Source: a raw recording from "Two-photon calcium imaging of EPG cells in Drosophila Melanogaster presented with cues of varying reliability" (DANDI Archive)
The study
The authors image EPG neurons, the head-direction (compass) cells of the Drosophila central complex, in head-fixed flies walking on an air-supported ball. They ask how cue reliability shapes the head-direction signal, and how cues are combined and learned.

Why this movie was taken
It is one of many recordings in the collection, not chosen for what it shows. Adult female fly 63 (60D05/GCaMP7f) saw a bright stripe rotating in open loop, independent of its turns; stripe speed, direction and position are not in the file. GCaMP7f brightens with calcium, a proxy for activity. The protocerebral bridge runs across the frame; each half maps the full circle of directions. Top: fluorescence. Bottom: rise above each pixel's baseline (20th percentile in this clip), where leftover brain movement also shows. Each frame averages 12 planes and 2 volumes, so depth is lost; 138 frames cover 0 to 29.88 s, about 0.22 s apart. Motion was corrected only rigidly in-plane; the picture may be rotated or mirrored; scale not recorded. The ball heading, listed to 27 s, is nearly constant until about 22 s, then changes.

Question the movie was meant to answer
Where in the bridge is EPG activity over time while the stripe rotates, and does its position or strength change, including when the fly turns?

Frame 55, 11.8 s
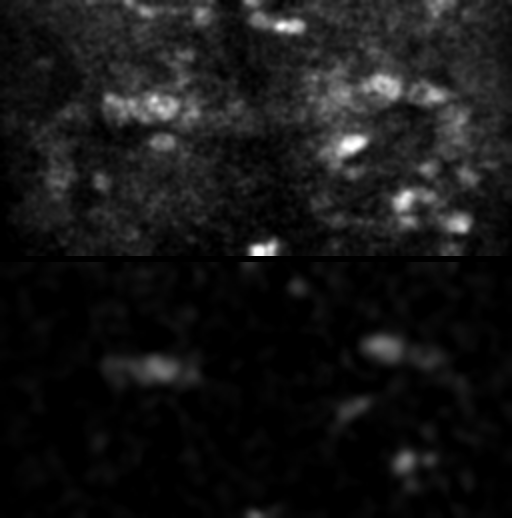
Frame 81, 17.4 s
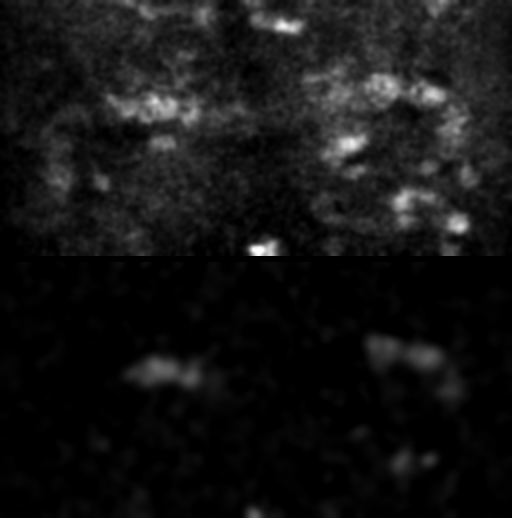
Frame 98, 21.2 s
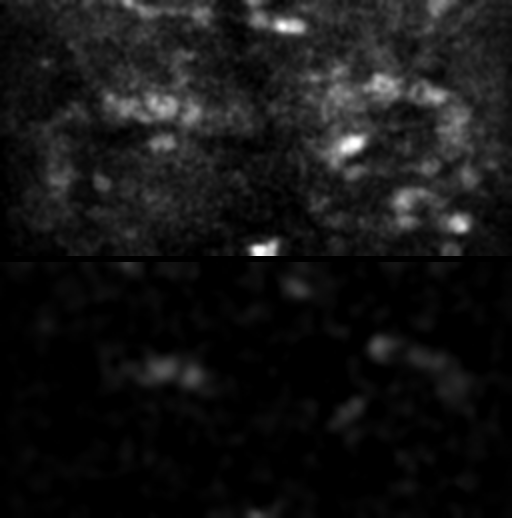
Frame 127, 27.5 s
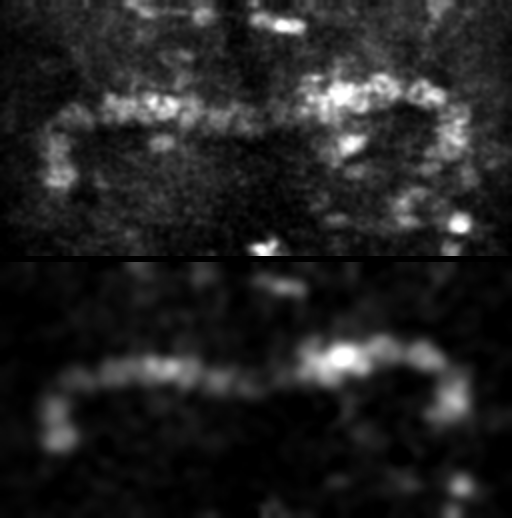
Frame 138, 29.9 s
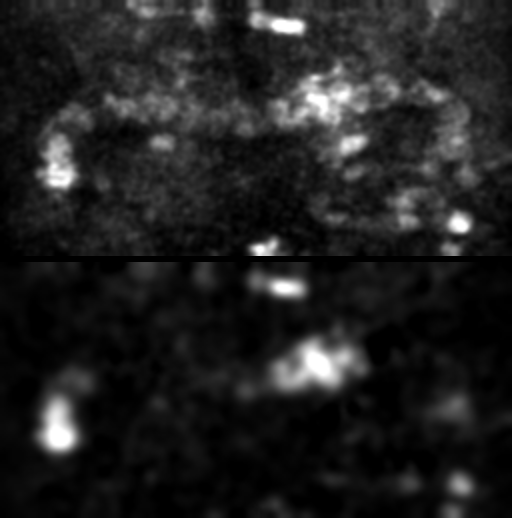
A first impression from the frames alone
EPG gain rises severalfold while the compass keeps the same circuit. Seen: the bump is weak at 22.0 s, bright by 23.8 s and stays strong to the end, while the roughly 2 s cycle continues. The listed ball heading starts changing at about 22 s. Inference: walking or arousal raises the gain of EPG neurons without passing control of position from vision to self-motion. From other work, bump amplitude varies with turning speed. A several-fold step with preserved timing suggests that strength and position are set separately. This is one transition in one fly, and a focus change occurs at about the same time.

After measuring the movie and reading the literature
Fly compass brightens with walking, keeps following stripe
When a still fly starts turning on its ball, its compass cells become about three times more strongly active, yet the activity keeps circling at the same rate, as if still following the rotating stripe, and hardly follows the fly's own turns.

The fly's compass cells form a patch, or bump, of activity on each side of the protocerebral bridge. While this fly stood still, a weak bump alternated between two places on each arm every 1.94 s. When the listed heading began to change, bump amplitude rose from 89 to 290 raw units and exceeded an early-noise threshold in 30 of the last 31 frames. Modulation at the cycle period rose about 2.8-fold, and troughs rose at 5 of 5 sites. So this is a tonic lift plus larger modulation, not pure gain.

In this movie focus is an unlikely chief cause. The bridge rose 1.46-fold against 1.10 elsewhere, in-plane shift was at most 0.3 px and sharpness was about unchanged. Depth change cannot be fully excluded, because planes are averaged and there is no red marker.

The cycle rate persisted, 0.5155 against 0.520 Hz. Timing was not exactly preserved: one transition was about 0.4 s late, and a lasting 23-29 degree phase shift followed. That shift counts against a strict reading.

Turning seconds had higher amplitude than still seconds in 5 of 5 movies from 3 flies, but clearly in only 3 of 5. Two fly 68 movies are not significant, and fly 62 also shows strong brain movement. I then asked how much the fly's own heading moves the bump, fitting a weight where 1 means full following. The best weight was at most 0.2 in size in 5 of 5 movies, and the fit recovered a planted 0.5 in 5 of 5. The test is decisive only in the two fly 63 movies. In the second of these, heading swept 435 degrees and phase varied by 3.7 degrees SD.

Cycle rates near 92-95 and 184-186 degrees per second fit the paper's 90 and 180 degree protocol, which makes the stripe the likely driver. Stripe position is not in the file, so that is inference. So is the cause of the brightening: turning, forward walking and arousal are not separated, and in fly 63's second trial the rise starts about 1 s before the listed turning.

The main result is ordinary. Fisher et al. 2022 report EPG amplitude correlating with rotational speed through ExR2, confirming earlier work. Turner-Evans et al. 2017 report amplitude, not width, varying with angular velocity. The source describes these recordings, but the passages read do not relate amplitude to walking. What remains is a clean example of strength and position measured together, in few flies.

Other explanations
1. Focus or brain movement as the main cause (about 5% for the main movie; a real contributor in fly 62). For: off-bridge fluorescence rises in 5 of 5 movies (1.04-1.18x), the non-bridge correlation falls slightly, no red marker. Against in the main movie: bridge 1.46x vs off-bridge 1.10x, off-bridge pixels 0.96-1.26x (5th-95th percentile), shift at most 0.3 px; locked modulation rises 2.8x.

2. Pure multiplicative gain. Not supported: level rises about 4.7x and modulation 2.8x, troughs rise at 5 of 5 sites. The baseline comes from the same clip, so exact ratios are soft.

3. Self-motion moves the bump. For: the lasting 23-29 deg shift, and best heading weights of -0.1 to -0.2 in 3 of 5 movies. Against: weights near zero, with a positive control, and 0.0 in the clearest movie. A small weight is not excluded. Heading is listed only once a second, so fast turns are smoothed.

4. Slow strengthening of the stripe input by learning or dopamine. Not separable here; the fall when fly 62 stops favours an acute effect, with the movement caveat.

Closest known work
Nearest: PMC9729112 (opened), Fisher et al. 2022. EPG bump amplitude correlates with rotational speed (Fig. 4d), 'confirming the findings of previous reports'; inhibiting ExR2 almost abolishes this. Same: EPG, jGCaMP7f, fly on a ball, stronger bump with turning. Differs: ellipsoid body, averages across flies, not bump phase through a rest-to-turning step under an independently rotating stripe.

PMC5440168 (opened), Turner-Evans et al. 2017. EPG bump amplitude but not half-width varies with angular velocity (Fig. 9D,E); more forward walking at 31°C gives a high-amplitude bump, and not with P-ENs blocked. No open-loop stripe in the passages read.

PMC12321575 (source, opened): describes these open-loop recordings; amplitude not tied to walking in the passages read.

PMC12724720 (opened at a few passages): neuromodulators track locomotion and head direction; no direct test of this.

Requested but not in the open collection, so not used: PMC4704792, PMC7753972, PMC8115876.

Left as new: only the joint description of strength and position across one transition per movie.

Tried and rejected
Main-movie focus or motion as chief cause: rejected. Contrast scaling or saturation: one fixed contrast, 0.09% saturated. Change of cycle rate: 0.5155 vs 0.520 Hz. Bump following heading: rejected as a main effect. Linear phase-on-heading fit gave slopes 0.10, 0.016, -0.205, 0.071, -0.015. Frame-by-frame phase was too coarse (residual SD 53 deg) because the bump toggles between two places, so one-cycle fits were used.

Projection and excerpting: averaging 12 planes and 2 volumes loses depth but cannot itself make a step limited mainly to the bridge. The 20th-percentile bottom panel hides early activity and exaggerates the apparent step, so the top panel was used. The movie is the whole recording (volumes 1-276), so the step is not a splice; it holds only one transition.

Closed-loop movie not opened: a different cue arrangement, no sustained still period listed. First plotting call failed on a mask size after printing its numbers.

